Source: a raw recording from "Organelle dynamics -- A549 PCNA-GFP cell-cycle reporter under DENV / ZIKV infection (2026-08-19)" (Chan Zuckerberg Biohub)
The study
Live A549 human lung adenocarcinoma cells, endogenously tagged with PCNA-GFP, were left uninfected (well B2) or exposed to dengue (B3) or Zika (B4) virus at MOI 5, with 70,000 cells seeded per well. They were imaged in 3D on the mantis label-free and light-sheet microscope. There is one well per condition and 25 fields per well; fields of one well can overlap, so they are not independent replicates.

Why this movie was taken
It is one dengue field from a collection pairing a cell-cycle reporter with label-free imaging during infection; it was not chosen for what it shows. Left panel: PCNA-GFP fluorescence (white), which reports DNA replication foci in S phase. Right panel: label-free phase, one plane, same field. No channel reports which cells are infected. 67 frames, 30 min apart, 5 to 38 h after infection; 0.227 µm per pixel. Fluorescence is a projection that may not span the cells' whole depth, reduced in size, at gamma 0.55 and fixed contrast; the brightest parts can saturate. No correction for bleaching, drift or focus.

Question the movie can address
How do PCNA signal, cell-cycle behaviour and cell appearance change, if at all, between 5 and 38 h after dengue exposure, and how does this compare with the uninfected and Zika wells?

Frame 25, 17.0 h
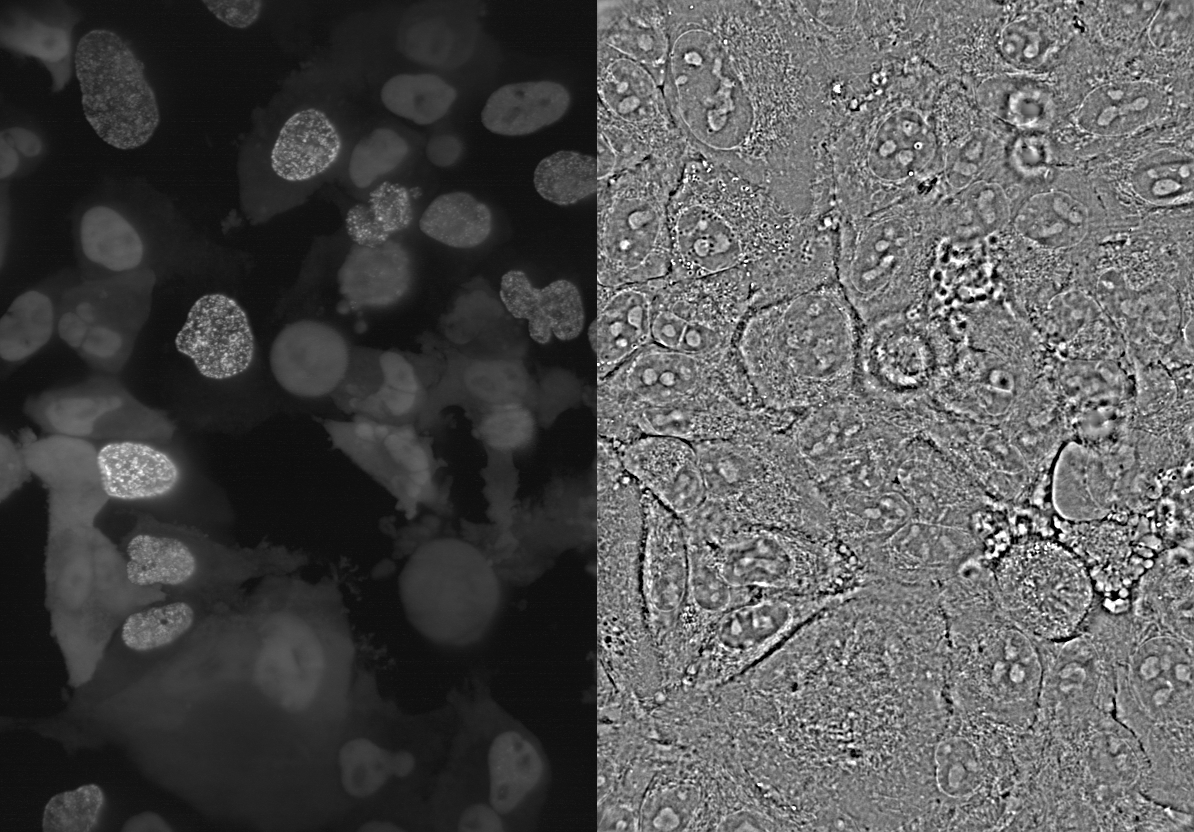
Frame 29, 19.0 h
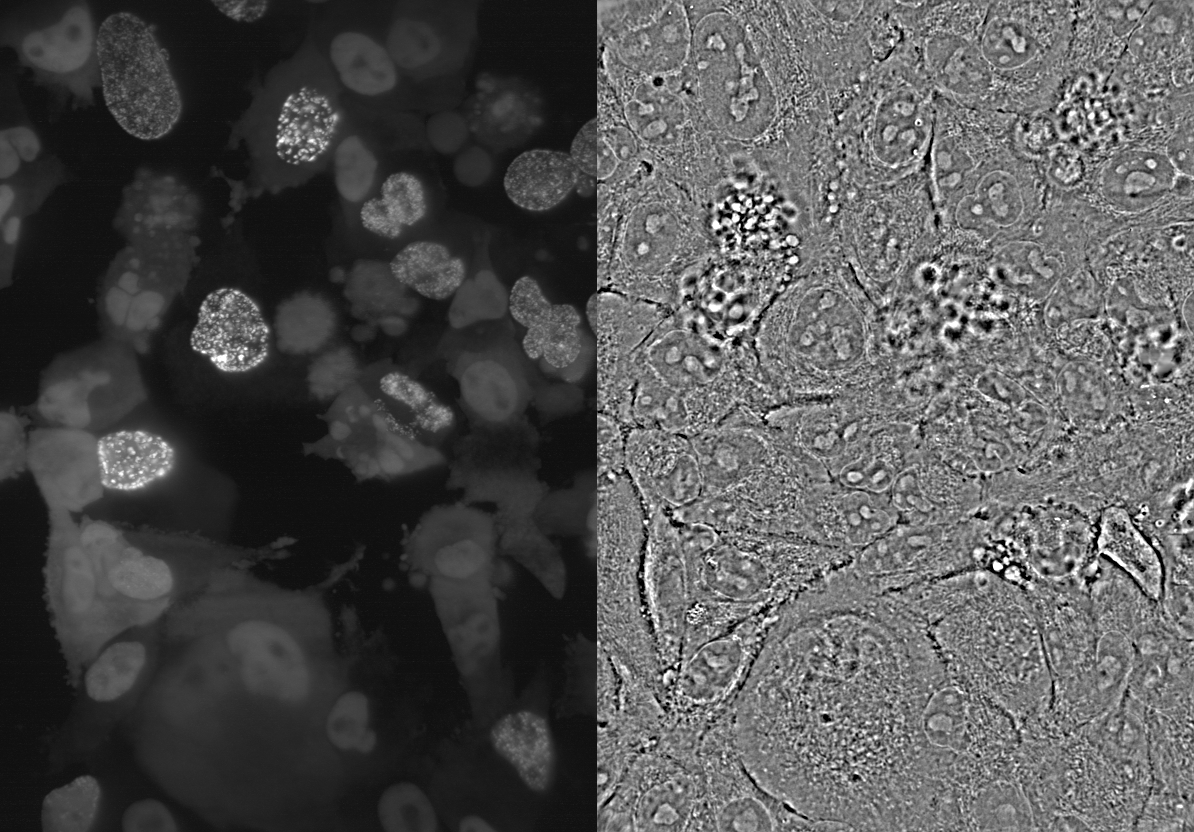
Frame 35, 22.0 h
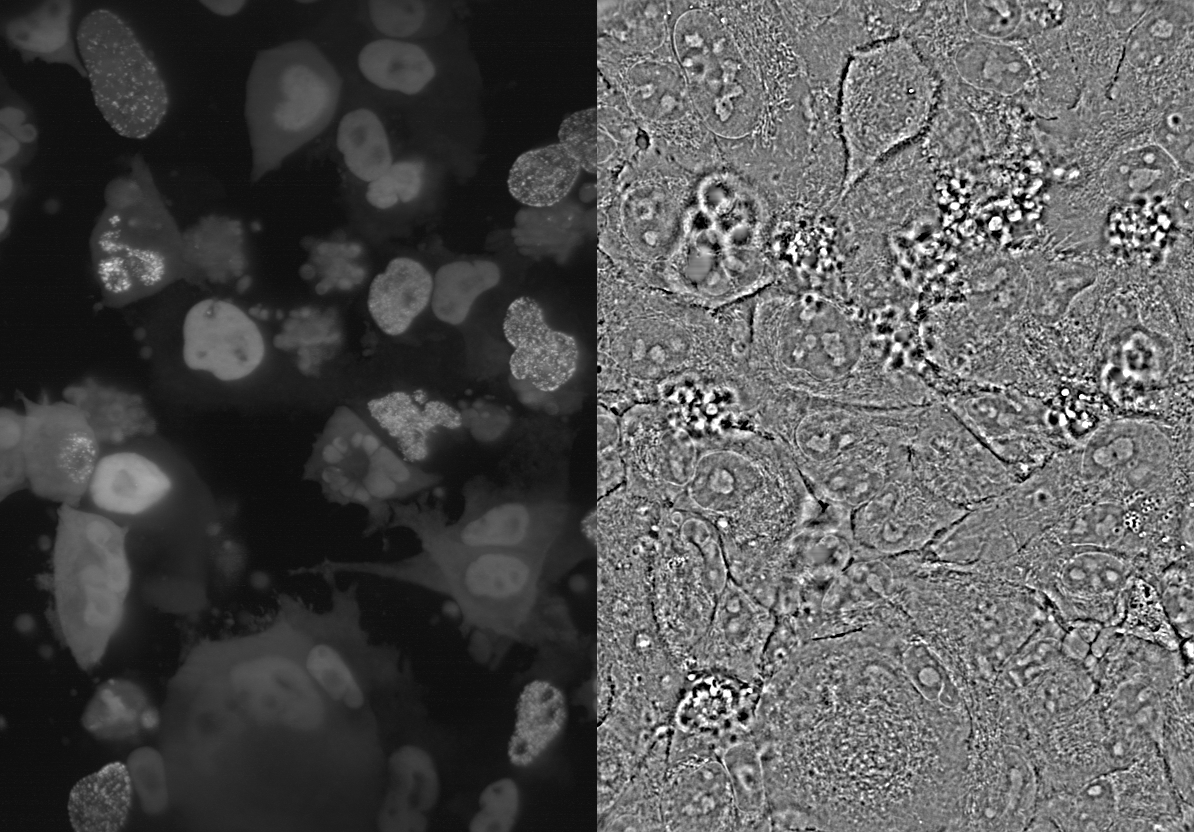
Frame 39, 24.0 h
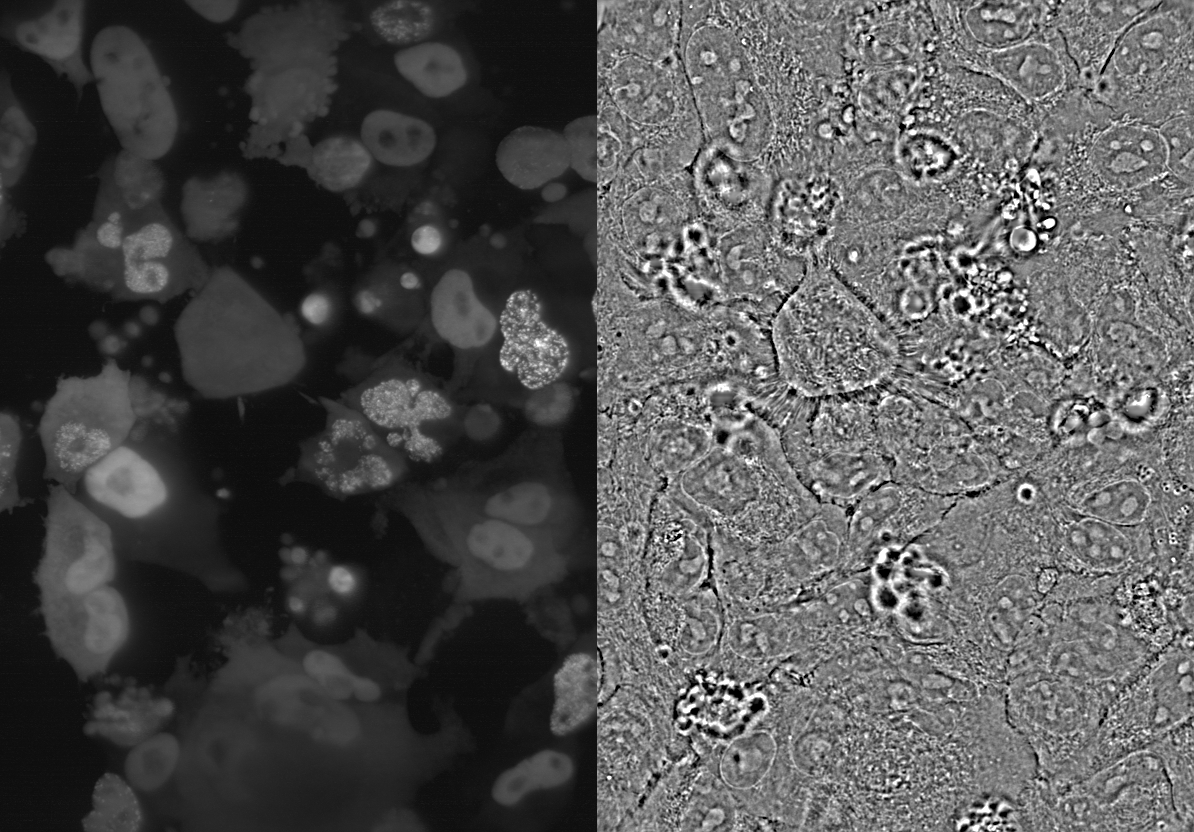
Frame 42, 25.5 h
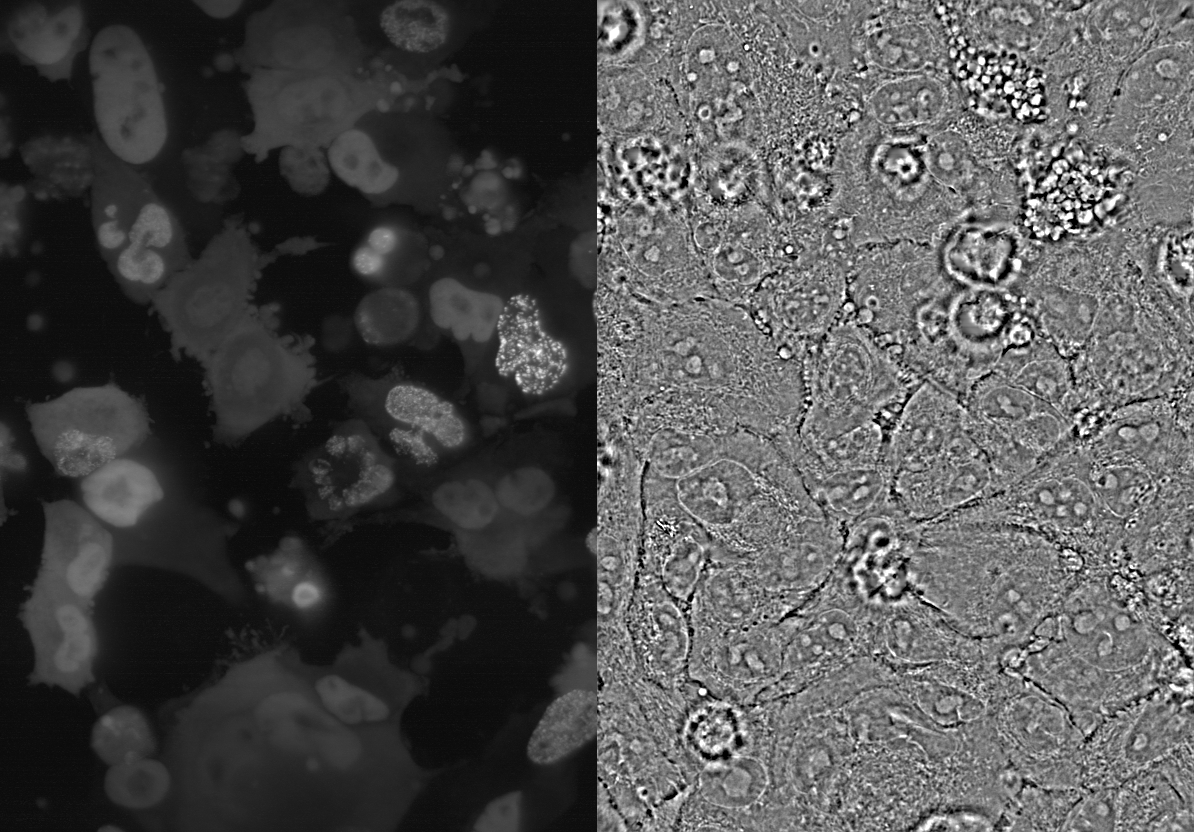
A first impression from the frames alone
PCNA-bright cells are selectively lost while PCNA-poor cells stay flat and keep dividing. Seen: nearly all rounded or vesicular remains carry PCNA signal, whereas a continuous sheet of flat cells with little signal persists to 38 h and includes metaphase plates at 14.5 and 29.5 h. Known: dividing cells need PCNA, so dim cells probably express mainly untagged protein. Inference: the tagged population may be a distinct subclone with greater infectability, weaker interferon response, a tag-related replication defect or greater light sensitivity. The summary reports that bright cells survive in uninfected fields, so an interaction between infection and tag or subclone is the interesting possibility. Rounding concentrates the signal and biases this reading.

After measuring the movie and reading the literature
In dengue, tagged cells dominate the earlier deaths
The culture mixes cells that glow with tagged PCNA and cells with no measurable glow, and in one dengue-exposed field 64 of 66 dying or rounded bodies that appeared after 14.5 h were glowing, but non-glowing cells also died in two other dengue fields, and whether dengue itself causes the difference was not tested.

The test that would decide this, survival of each cell by its tag class at 5 h in the three wells, could not be run; tag-negative nuclei were not trackable in phase. What follows counts rounded or rough bodies.

The dim cells are tag-negative, not PCNA-poor. In the main field 7 chosen dark nuclei read 0.2-1.9 units above background and 16 tagged nuclei 40-328; two metaphase plates at frames 20 and 50 read at background. Dividing cells need PCNA (established knowledge), so these carry untagged PCNA (inference). Both kinds are visible in the uninfected and Zika fields. The record does not mention this.

Bodies were located by phase texture, blind to GFP. After frame 20, 64 of 66 in the main field were tagged, 23 of 35 in field 85 and 26 of 31 in field 08: 113 of 132 in all, with 9 dark and 10 ambiguous. Shapes moved at random predict about half. In all three fields the excess is clearest at 26-30 h, with 4-15% dark against 41-59% expected.

Several results speak against a wider claim. Tag-negative cells die: two were followed from flat to dead in field 85, and field 08 has dark remains. By 32-38 h the dark share is 0.20-0.25 in both, and some stricter or earlier tests there lie within chance. Live tagged area falls only in the main field; in the other two it is tag-negative area that falls. Many tagged cells stay flat to 38 h. In Zika, 18 of 23 bodies are also tagged, though four of six shift tests are within chance, so specificity to dengue is not shown. The uninfected fields had two tracked bodies, both dark: they show that tagged cells persist there, but cannot test the bias, and they are sparser.

So, seen: in three dengue fields of one well, possibly overlapping, tagged cells are over-represented among the earlier dying bodies. Untested: cause, infection status, and independence of deaths within lineage patches. A clonal or derivation difference in susceptibility is the simplest explanation (about 0.5); patches meeting infection foci is the main rival. Blur in the projection and the single phase plane may shift the counts but are unlikely to create two signal classes. Dead cells do not simply turn green, since a traced dark one stayed dark.

The nearest opened paper shows clone-dependent pestivirus susceptibility in edited MDBK cells (PMC8704300); what is left is the side-by-side human case under dengue. The practical point is that PCNA readouts here describe only the tagged subpopulation.

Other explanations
1. Patchy lineages meeting local infection foci, so one patch's deaths count many times. Not excluded: random shifts do not model lineage or foci. About 0.2.
2. Optical or death-related positives: rounding concentrates GFP, blur from tagged neighbours covers dark bodies, dead cells autofluoresce. Against autofluorescence: a traced dark cell stays dark for at least 9 frames after dying. Blur and the 10 ambiguous bodies remain a bias. About 0.12.
3. Leakage of GFP from lysed tagged cells would hide the bias, not create it, and may explain some late dark bodies; the two traced field-85 cells were dark before death.
4. Light sensitivity of GFP cells. Against: tagged cells persist in uninfected fields under nominally the same imaging. An interaction of light with infection, or with density, is untested. About 0.08.
5. Tag impairs PCNA. Against: tagged cells form replication foci and divide. About 0.05.
6. Untagged dead cells float off unseen. Against: the sheet stays continuous and dark bodies remain attached where seen. About 0.03.
7. Cell-cycle phase. Against: absence of signal is two-class and dark cells divide. About 0.02.

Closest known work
Nearest opened: PMC8704300 (passages read). Same: edited bovine MDBK clones differ in susceptibility to a pestivirus, and clonal selection is a stated caution. Differs: receptor knockout, other virus, separate cultures. Left as new here: tagged and tag-negative human cells side by side in one dengue-exposed dish, with unequal death.
PMC6912272 (passages read): Zika apoptosis in A549 is late and moderate. Same: fits the few deaths in the Zika field. Differs: no tag classes.
PMC3966871 (passages read): dengue-2 in A549 lowers cell-cycle proteins. Same: virus and cell line. Differs: bulk proteomics.
Not opened, openings only: PMC5464964 (endogenous PCNA tag as a cell-cycle reporter; no infection), PMC12346671 (knock-in pools and clonal variability; no infection), PMC10374626 (cell state and HSV-1 outcome; other virus).

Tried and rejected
Net loss of the tagged population as a general result: rejected, 1 of 3 dengue fields. Exclusive death of tagged cells: rejected by traced dark deaths. Dead-cell autofluorescence as main cause: rejected. Dengue specificity: not supported, Zika 18 of 23 tagged. Early rough objects (frames 1-24): no significant enrichment, and they include granules and mitoses. Per-class survival and per-class division rates: not measured. Checks gave no usable output, so field 08's dark deaths rest on coarser frames.
Could the rendering have produced it? Gamma 0.55 lifts faint signal, so dark nuclei at background are not hidden by display; but a projection of incomplete depth can miss or blur floating bodies, the phase panel is one plane and misses bodies out of plane, and live-area figures depend on a grey threshold and on spread of cytoplasmic GFP. Background drifted (12 to 18 to 7), so thresholds were relative to each frame. These may change the counts; they are unlikely to create the two classes.

